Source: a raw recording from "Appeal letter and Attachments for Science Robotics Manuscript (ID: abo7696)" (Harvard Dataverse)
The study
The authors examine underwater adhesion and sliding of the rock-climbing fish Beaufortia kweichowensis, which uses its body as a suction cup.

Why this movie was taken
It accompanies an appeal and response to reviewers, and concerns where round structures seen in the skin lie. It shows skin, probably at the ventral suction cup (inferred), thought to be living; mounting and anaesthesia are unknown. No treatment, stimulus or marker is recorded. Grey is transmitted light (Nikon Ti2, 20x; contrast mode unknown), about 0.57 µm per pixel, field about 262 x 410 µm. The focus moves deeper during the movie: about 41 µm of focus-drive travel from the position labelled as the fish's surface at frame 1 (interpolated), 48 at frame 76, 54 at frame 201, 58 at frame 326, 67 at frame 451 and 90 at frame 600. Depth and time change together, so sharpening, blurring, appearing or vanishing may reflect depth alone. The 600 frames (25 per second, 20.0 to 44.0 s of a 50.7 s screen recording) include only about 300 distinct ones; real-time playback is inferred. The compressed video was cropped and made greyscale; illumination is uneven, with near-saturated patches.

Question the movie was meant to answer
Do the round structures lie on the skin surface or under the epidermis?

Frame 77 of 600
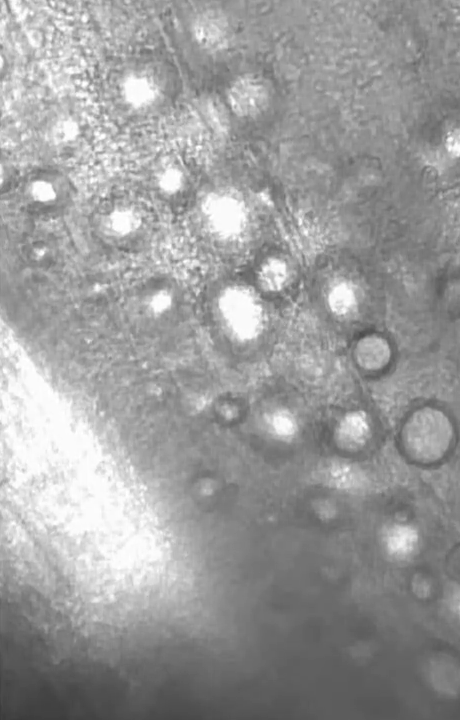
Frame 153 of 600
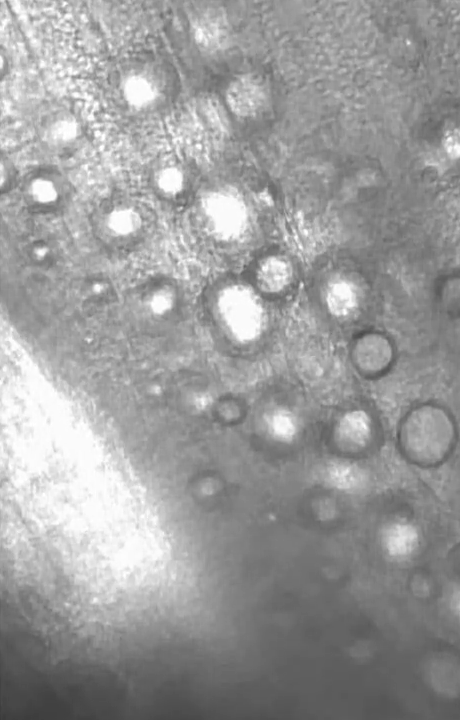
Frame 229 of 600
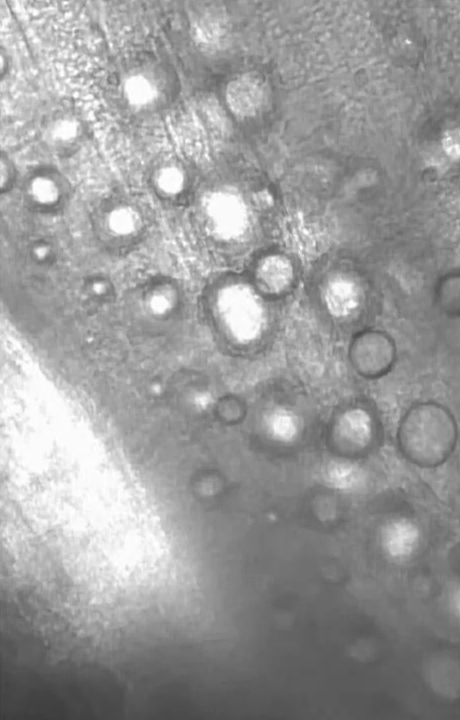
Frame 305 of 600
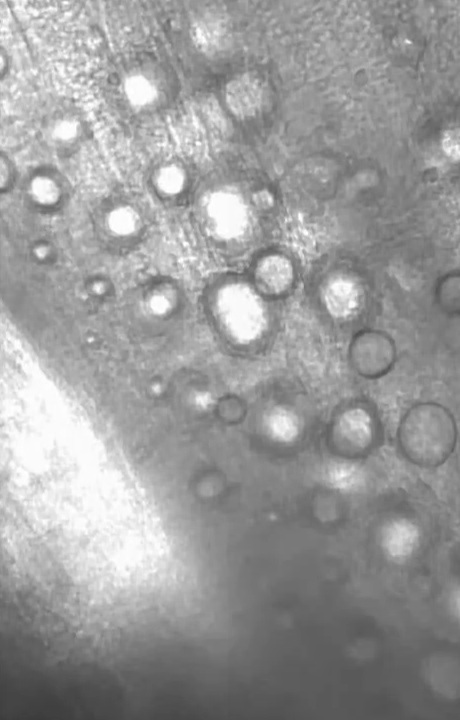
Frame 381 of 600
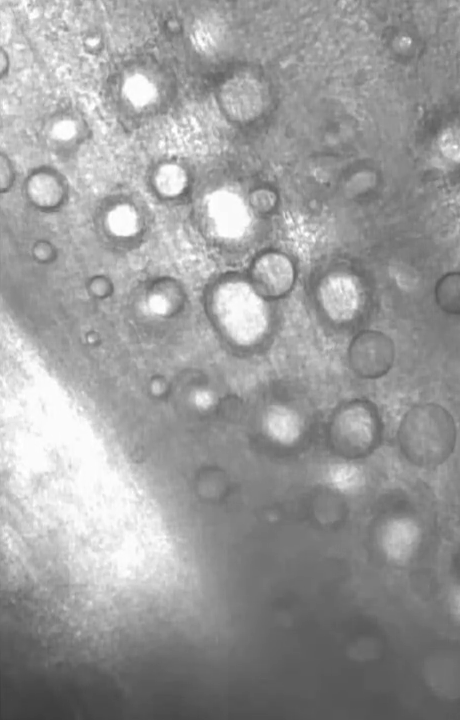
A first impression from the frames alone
One column appears to give the local order: cell-like granules, then fibres, then the round body. Seen: this disc's interior looks speckled like the surrounding granular mosaic (about frames 69–308). It is then crossed by fine parallel lines (about 325–513), and its own rim is crispest only afterwards (about 479–569). Inference: within a single body's footprint, small cells lie shallowest, fibres next and the body's equator deepest. This is more direct than comparing different regions, because tilt across the field cannot produce it. If the granules are epidermal cells and the lines dermal collagen, this body is dermal or deeper. Caveat: a refractile sphere can relay an image of structures behind it, so speckles or lines could come from the far side.

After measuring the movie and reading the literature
One disc: speckles, a local line, then rim
As focus moves down through one round body in a rock-climbing fish's skin, fine speckle is clearest first, a line appears in part of it, and its outline sharpens last, but this does not show which tissue layer the body lies in.

What cannot be tested comes first. To place this body in a skin layer one needs to know that the speckles are epidermal cells, that the lines are collagen, and where the basement membrane lies. No marker or vertical section exists here, and there is no second movie.

What is seen concerns one body in one movie. Its outline is sharpest at about 83 µm of focus travel. The speckle inside it is clearest much earlier, at 47–49 µm. Between them a line appears in the lower half, clearest at about 71 µm. The order the reader described is there, but narrowly: only 2 of 8 sectors show a line specific to the later stage, one of them marginally, and the upper half shows none above the limit. The early speckle is itself elongated along about 60°, so "cells, then fibres" is not a clean change of texture.

The surroundings do not confirm a stack. Speckle is clearest at a similar depth in 4 of 8 neighbouring sites. Lines pass the noise limit at 10 of 13 outside sites; 5 peak shallower than those in the disc, 2 at a similar depth and 3 deeper. In other bodies, speckle comes into focus above the outline in 5 of 5 with enough unsaturated data, two of them at the edge of the range, while two poorly testable bodies went the other way. No other body showed the full three-step order.

The body's own optics remain a problem. In 9 of 9 bodies the centre dims as focus goes deeper, as expected for spheres that converge light. This disfavours gas bubbles (PMC5110960) but means the body can relay an image. The pattern's scale is stable in the speckle stage (control), favouring direct view there. In the line stage it shrinks slightly more than outside over longer gaps, so relay of the line is not excluded.

Could processing create this? Averaging no: 2-frame averages give the same line peak. Long frozen compression no: the longest near-still run is 2 steps. Projection through the thick transmitted-light sample could: out-of-focus layers overlap in every frame, and the excerpt begins about 41 µm down, so shallower peaks cannot be seen.

The deepest focus, 90 µm, is within the 136–195 µm cited for a mud loach epidermis, so an epidermal position remains possible. The record already states that these are vesicles under the epidermis; PMC10408705 reports such vesicles. What is left as new is one body's focal order.

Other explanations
1. Lens relay of structure behind the body, about 30%. For: centre brightness falls from shallow to deep focus in 9 of 9 bodies, and 7 of 9 end darker than surroundings (A +4 and L +25 do not within the range). Line-phase scale over 48–60 frames is 0.88 in A's lower half against 0.93–0.98 outside: a small shrinkage, but outside patches shrink too. Against: best scale over 24-frame steps is 0.95–1.0, as outside (0.95–0.98). Not excluded.

2. A fibre sheet over A, about 25%. For: one site below right has lines at 75° peaking at z 75, like A. Against: most of A's sectors lack a late-specific line (6 of 8), and 5 of 10 outside line sites are shallower; two sites on the right run at 165° and 105°.

3. Fold or seam in A's wall, about 30%: one line, stable in place, ending near the rim by eye.

4. Other, including surface ridges or cell borders rather than fibres, about 15%.

Body identity: mucous or club cell within the epidermis, or lipid-filled cell below it, both open. Gas bubble disfavoured by the brightness sign (9 of 9), if the light comes from the far side as recorded.

Artefact: see report. Saturation rejected for A (at most 0.01), not for other bodies.

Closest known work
PMC10408705 (passages opened): nearest. Same fish, transparent vesicles. Left as new: only the focal order within one body, n = 1.

PMC5110960 (passages opened): same fish, round structures of about 50 µm called microbubbles between skin and cover glass. Differs: bodies here focus at several depths and brighten like converging lenses.

PMC10615986 (passages opened): ordinary teleost order of epidermis, basement membrane and collagenous dermis; cites 136–195 µm for mud loach. Different species, stained sections.

PMC3511466 (only abstract text returned): large club cells inside a catfish epidermis.

PMC9680415 (only a reference-list match): hillstream loach disc; nothing relevant returned.

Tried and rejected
Against my reading, all reported: whole-disc anisotropy does not separate a granular from a line stage (high from frame 8; lowest, 0.20, at 408). A lower-left window is elongated from the start (peak 0.84 at frame 154), probably the disc's bright edge. Two sectors are elongated early as well as late. My first draft said adjacent lines lie about 15 µm shallower; this holds for only 5 of 10 sites and is narrowed. My first draft's claim that lines lie at similar depths in T, A, J and E rests on viewing and was not reproduced by measurement: window peaks scatter (T z 57–86, J z 48–82; E was not included in that measurement). It is no longer used against the relay. Rim fits for E, F, G and K are poorly localised and not used; B, C and J are broad. Long-gap registration hit the search edge, including in a control patch. The first run of the extra test failed on a formatting error and was repeated.

